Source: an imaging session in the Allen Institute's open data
# A picture the cortex sees and the mouse ignores

This mouse was learning to lick whenever a flashing picture was replaced by a different one. For seven of the eight pictures she did so. For the eighth she never licked in time: it arrived 35 times with water on offer, and she earned nothing. Yet hundreds of neurons in her primary visual cortex responded to that picture, and their pattern identified it every time.

She also ran almost without pause, and answered changes by braking hard. Rewarded stops briefly cut the cortex's response to about a third, while a small group of neurons, most common just above the hardest-hit depth, became more active. Activity in this patch of cortex was therefore a reliable guide to what was on the screen, scaled with what her legs were doing, and said surprisingly little about whether she would lick.

## The circuit and the experiment

The primary visual cortex (V1) receives signals from the eye by way of the thalamus. They arrive mainly in layer 4, pass up to layers 2 and 3, and go on to layer 5 and to other brain areas. Inhibitory neurons and inputs that report the animal's state adjust the signal along the way.

The mouse, a six-month-old female, carried a calcium indicator (GCaMP8s, tethered in the cell body) that makes a neuron brighten when it fires. It was expressed across neuron types, so excitatory and inhibitory cells are mixed here and cannot be told apart. A two-photon microscope followed 3,347 neurons in a column 400 µm wide, at eight depths from 56 to 329 µm, about nine times a second. Layers were not confirmed anatomically. From the size and packing of the cell bodies, I take 94–212 µm as layers 2 and 3, and 252–290 µm as layer 4, give or take a plane. The sparse top plane lies near the border of layer 1.

The session belongs to the training stage that introduces natural photographs. A picture flashed for a quarter of a second every three quarters of a second, with grey in between. After a variable number of repeats it changed, and a lick within 0.75 s earned water. Eight changes that brought free water are not scored. The hour of task was flanked by two five-minute spells of grey screen, and ten showings of a 30-second film came last. Below, a "response" is the percentage by which a cell brightens in the first third of a second after a flash begins. All measurements come from this one session; other work is cited by name.

## One picture is never answered in time

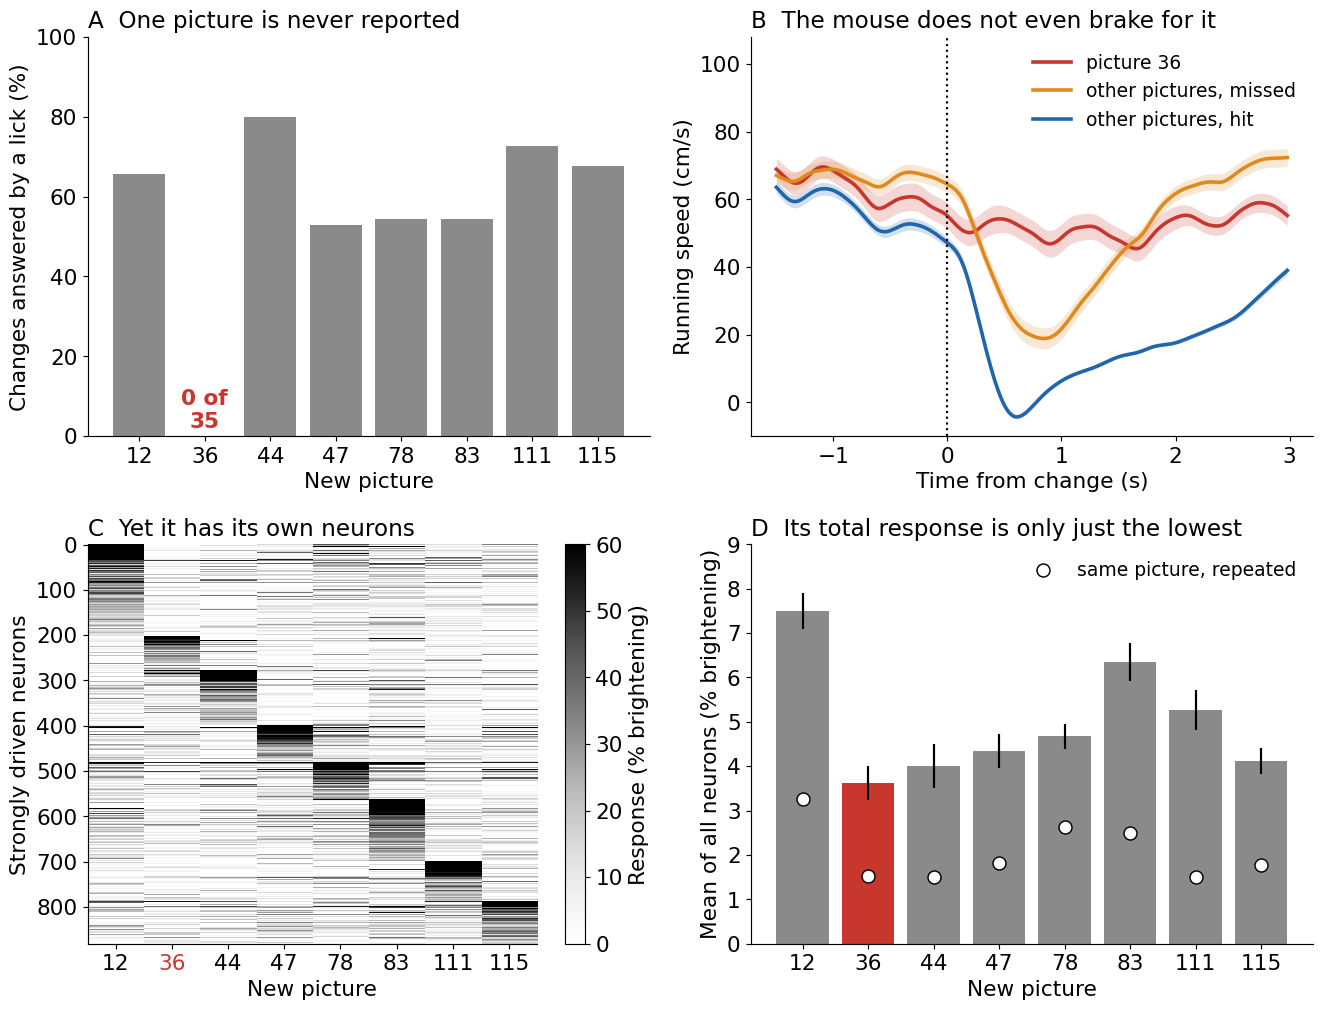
The mouse reported 154 of 241 changes to seven of the pictures (64%, ranging from 53% to 80% by picture). She reported none of the 35 changes to the one numbered 36 in the Allen set (panel A), though seven drew a late lick within 1.5 s. Flagging motivation does not explain this. In the first 46 minutes, when she caught 76% of the other changes, she missed all 25 of these. The failure also ran in one direction only: when picture 36 gave way to something else, she licked on 22 of 36 occasions.

Her legs show that these were a different kind of miss. She averaged 52 cm/s during the task. On a successful trial she typically halved her speed within 0.26 s and licked at 0.55 s. On most missed changes to the other seven pictures she braked too, losing at least half her speed on 60 of the 85 that found her running (panel B). Many of those misses look like detections that came too late or were not followed through. In the first 46 minutes she succeeded on 89% of those pictures when running below 50 cm/s, but on only about half when above 70 cm/s.

Picture 36 made her brake on just 3 of 33 such occasions, about the same as the 10% for an unchanged picture.

Lopsided performance is known in this task. Mice often detect a change from one picture to another better than the reverse, and a model built on synapses that weaken with use captures part of that asymmetry (Hu et al., 2021, PLoS Computational Biology). This mouse shows an extreme version.

## The cortex registers the ignored picture

Picture 36 excited 585 neurons, within the range of 575 to 939 for the other pictures. For 105 of them it was the only picture that did so. Each picture had its own set of strongly driven cells (panel C, where the cells are sorted on half the trials and shown on the rest). The population's first quarter second of activity identified the new picture on all 284 changes in the session, judged on trials not used to learn the patterns. A random hundred neurons identified picture 36 about 88% of the time, against 85% for all pictures together.

The neurons also signalled that it was new. The pattern that distinguishes changes from repeats for the other seven pictures ranked a change to picture 36 above a repeat of it 94% of the time. The information needed to earn the water was present in V1.

A simple explanation would be that the rest of the brain adds up V1's activity and acts when the sum is large. Some results fit. Picture 36 gave the smallest average response to a change, 3.6%, barely above the 3.3% produced by mere repeats of the strongest picture (panel D). And a group of about 130 neurons that marked changes to many of the other pictures marked this one least.

But this column's sum fails as a rule. Picture 44 gave almost as small a response, 4.0%, and evoked the pattern most like that of picture 36, yet the mouse detected it best of all. While she was working well, 58 changes to other pictures evoked no more than picture 36's average, and she caught 48 of them. Hits did not evoke more activity than misses (4.7% against 5.5%, not reliably different).

My guess is that the circuits reading V1 had learned to act on some ensembles and not on this one. Such a gap could sustain itself, since a picture that never prompts a timely lick earns no water to teach it; this one brought only two free drops. The alternative is that her decision rested on another part of the scene. This column sees only a small part of the screen, and picture 36 might be much weaker elsewhere.

## Braking mutes the next thing the cortex sees

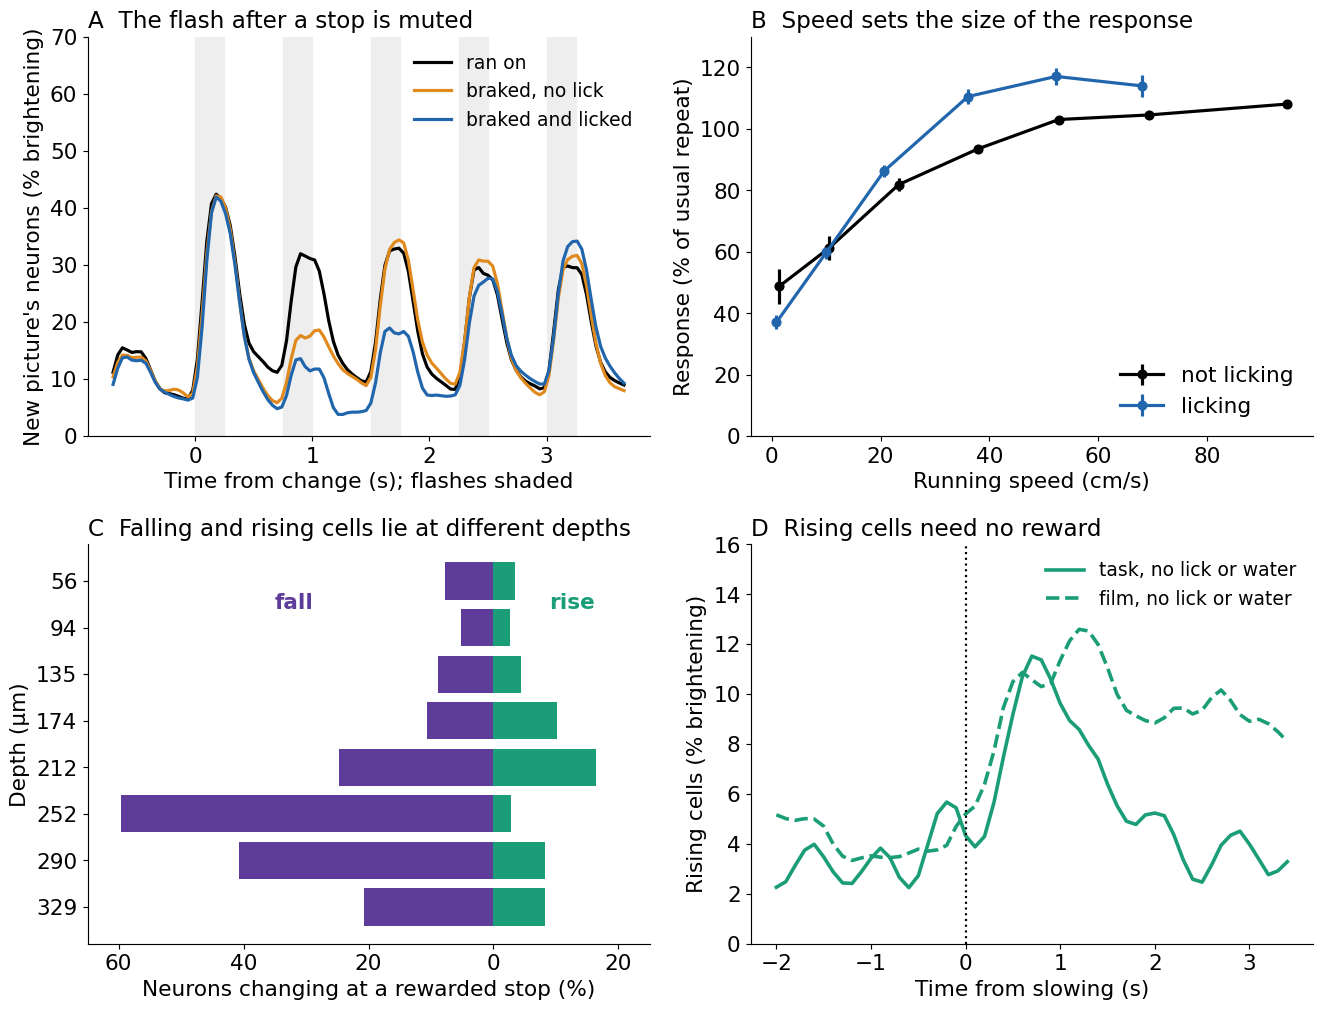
The first flash of a new picture drove its neurons equally well whether the mouse went on to lick, braked without licking or ran straight on (panel A). The three cases parted only afterwards. If she ran on, the second flash evoked 89% of the usual response to a repeat. If she braked without licking, it evoked 55%. If she braked and licked, it evoked 32%. After those rewarded stops the third flash reached 70% and the fourth 95%, so the cortex recovered in a little over two seconds.

Adaptation cannot account for the difference, because the sequence of flashes was the same in all three cases. Water and licking are not required either. Across the task, with no licking, responses climbed from 49% of their usual size near standstill to 103% at 45–60 cm/s, and then levelled off (panel B). Flashes during licking followed a similar curve. Most of the effect lay in the first 30 cm/s.

A hard stop could jolt the brain out of focus, but the least active tenth of the neurons, mostly in the upper planes, changed in brightness by a median of only 1% at these moments. Responses also stayed low, at 43%, during two long spells in which she stood still and licked. Closed eyes are an unlikely full explanation, since the muted pattern still identified the picture on 88% of rewarded trials. Gaze and pupil were not available, however, and either could contribute.

Running is known to enlarge visual responses in both V1 and the visual thalamus (Aydın et al., 2018, Nature Communications). The likeliest reading is that this mouse's cortex spent nearly the whole session in that amplified state and dropped out of it whenever she answered. The amplification came and went within about one flash. In an animal with this habit, a dip in activity after a reward can be largely a consequence of stopping.

## A stop hits one depth hardest and rouses a minority just above it

In the second or two after a rewarded change, 809 neurons (24%) became reliably less active and 248 (7%) became more active. The two groups were distributed differently (panel C). At 252 µm, the presumed layer 4, 60% of neurons fell and only 3% rose. One plane higher, at 212 µm, 25% fell and 16% rose. More than half of all the rising cells lay at 174 and 212 µm, probably the lower part of layers 2 and 3.

The fall began before the next picture appeared. In the grey gap after a rewarded change, estimated firing at 252 µm dropped to 16% of its level in the previous gap, against 24–72% at the other depths. The response to the following flash at that depth also shrank to 16% of normal. Deep cells were more active to begin with, which makes a fall easier to detect, but they also lost the largest share at 252 µm.

The rising cells might be mistaken for reward cells, but they needed no reward. As a group they brightened on all 22 changes at which the mouse braked without licking, and on all 13 stops during the film, when no water was given (panel D). They did not brighten when she ran through a change, or through those same film scenes. During the two long standstills they produced 6.5 large calcium bursts a minute, against 1.7 while she ran.

The falling cells were not their mirror image. They dipped at unrewarded task stops, but hardly at all at the gentler stops during the film. In the long standstills their estimated firing was only about a quarter below normal. Their deep dip belongs to the abrupt stop, whereas the rising cells seem to follow slowness itself, although both standstills also involved licking.

A sudden loss of thalamic drive would explain why the presumed input layer suffers most. The rising cells may be released from inhibition, since running activates all three major classes of inhibitory neuron during visual stimulation (Pakan et al., 2016, eLife). Both mechanisms are guesses here.

## Deep neurons respond more often, and every depth favours a change

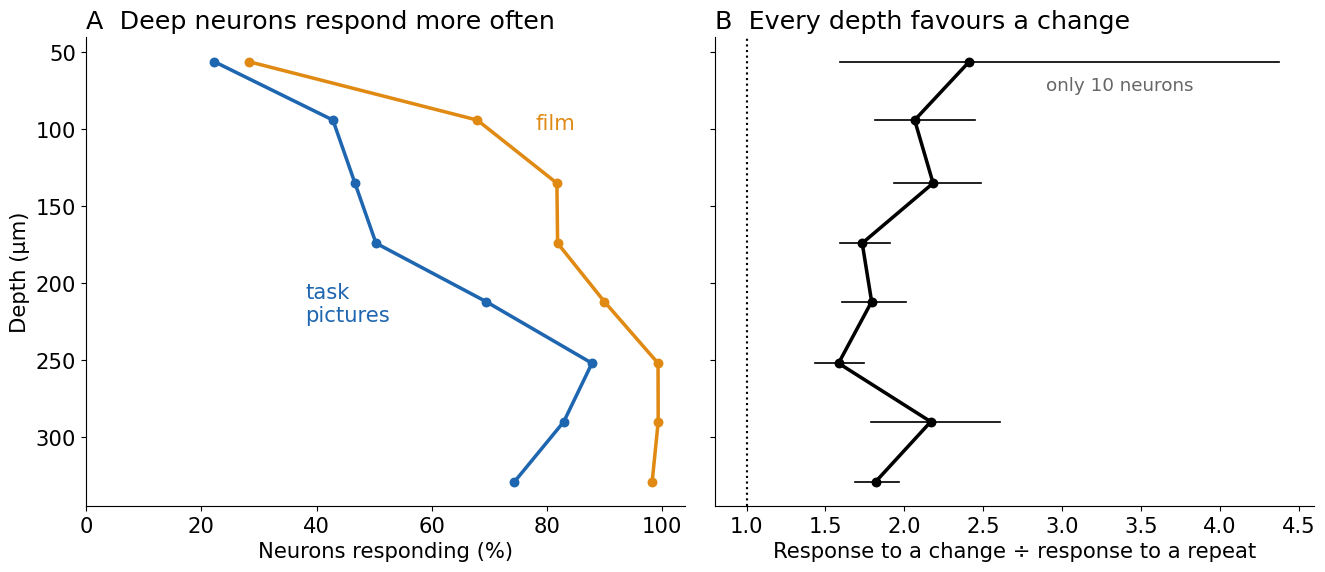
The task pictures excited 63% of all neurons, but that figure hides a steep gradient: 22% in the top plane, 43% at 94 µm and 86% at 252–290 µm (panel A). The gradient remained among cells recorded with similar noise. It agrees with the finding that responsiveness to gratings nearly doubles from upper layer 2 to layer 4 (O'Herron et al., 2020, eNeuro).

The preference for change varied less (panel B). Well-driven neurons responded about 1.8 times as strongly to a new picture as to the same picture repeated, allowing for the glow left by the previous flash, which otherwise exaggerates the preference of upper cells. The ratio was lowest at 252 µm, 1.6, and reached 2.1–2.2 at 94–135 µm. Estimated firing gave a wider gap, 1.7 against about 3. But this was no orderly climb away from the input layer: the ratio was also 2.2 at 290 µm, and the upper cells' lead in brightening nearly vanished on changes the mouse ran through.

Much of the preference is thus already present in the presumed input layer. In a model, synapses that weaken with repeated use can serve as the memory this task needs (Hu et al., 2021), and such weakening early in the pathway would be passed on to every depth. A higher firing threshold in the upper cells could add to it, and would also explain why fewer of them respond.

## Most neurons that ignore the pictures follow the film

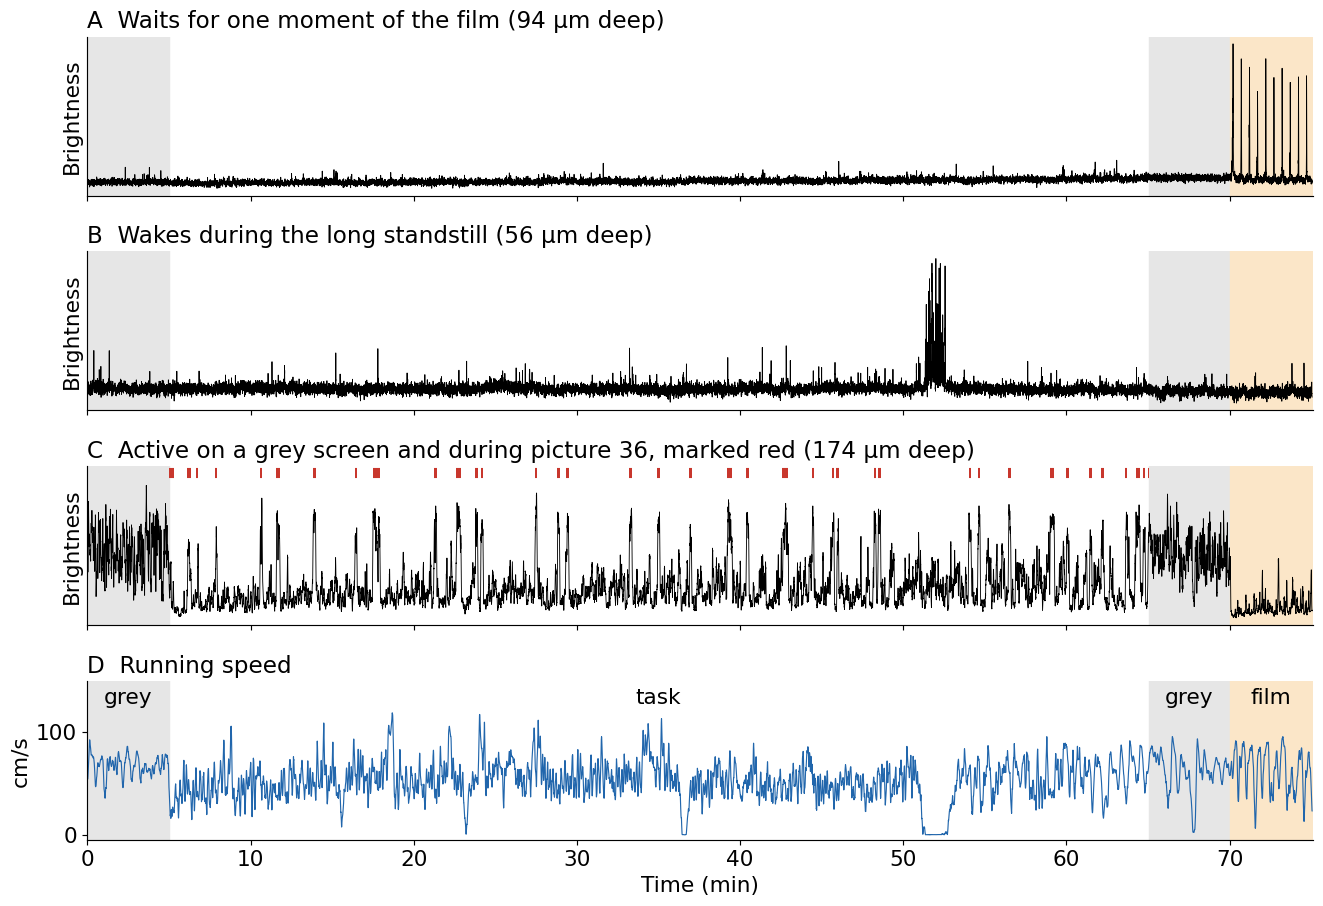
The eight pictures neither excited nor suppressed 991 neurons. The film reached 72% of these. Overall, 86% of neurons followed the film repeatably, including 98–99% at 252 µm and below. For 195 cells, the typical peak during a showing exceeded anything they had done in the preceding 70 minutes. One neuron at 94 µm stayed almost silent throughout the task and then brightened by about 300% on all ten showings, always between 9.5 and 9.9 s into the film (trace A). Its earlier silence most likely reflects narrow tuning and a small set of pictures.

Only 277 neurons (8%) passed no test of visual response, and three quarters of them lay in the top three planes. They made up 54% of the top plane and under 1% of the deepest three. Most were plainly alive, with 77% producing more than ten large bursts. Together they even identified the new picture on half the changes, where chance is one in eight. This survived subtracting the glow from surrounding tissue, which itself identified the pictures better still. Some are probably weakly visual cells that fall below the threshold one at a time.

Others may be waiting for a state. One cell in the top plane was nearly quiet except during the 87 seconds when the mouse made her longest halt and licked repeatedly (trace B). The picture then on the screen did not drive it while she ran, and a 21-second halt barely roused it. One episode cannot say whether it followed rest, licking or falling arousal. It does show how a mouse that moved for 93% of the session could hide a cell's role almost completely.

## On a blank screen, activity most resembles the ignored picture

The grey screen barely quieted the cortex. With the mouse running, estimated firing before the task was 79% of its level during repeated flashes, and afterwards 98%. The pictures mostly changed which neurons were active.

From moment to moment, this spontaneous activity had little in common with the pictures. Neurons with closely matching picture preferences fluctuated together only faintly, with correlations of about 0.01 against roughly zero for unrelated pairs, once the fluctuation shared by all cells was set aside. The patterns that distinguish the pictures held 0.8% of the remaining variation before the task and 1.0% after it. That is four to five times chance, as expected if similarly tuned cells share some connections, but an hour of viewing added little to it.

The average pattern on grey was more telling. Setting aside activity common to all pictures, it correlated across neurons at 0.34 with the pattern during repeats of picture 36, and at no more than 0.10 with those of the other seven. Picture 36 ranked first at matched running speeds, and in each grey period separately. It was also the last picture shown, but the likeness was already present, more weakly, before the task. Of 45 neurons clearly more active on grey than during the task, 22 were most active for picture 36, where an even split would give five or six. Trace C shows a striking case, a cell that was busy through both grey spells and came back to life nearly every time that picture returned.

Some V1 neurons prefer weak stimuli. VIP interneurons, an inhibitory class, are suppressed by high contrast, and layers 2 and 3 hold many excitatory cells that prefer low contrast (Millman et al., 2020, eLife). Picture 36 may present little contrast to this part of the visual field and so leave such cells running. I could not inspect the photographs, and one ignored picture in one mouse cannot establish a link. Still, the picture she treated as a non-event was the one that left this column closest to its state with no picture at all. If later training closed the gap while these neurons responded as before, the learning would have to lie elsewhere, most plausibly in the circuits that read them.

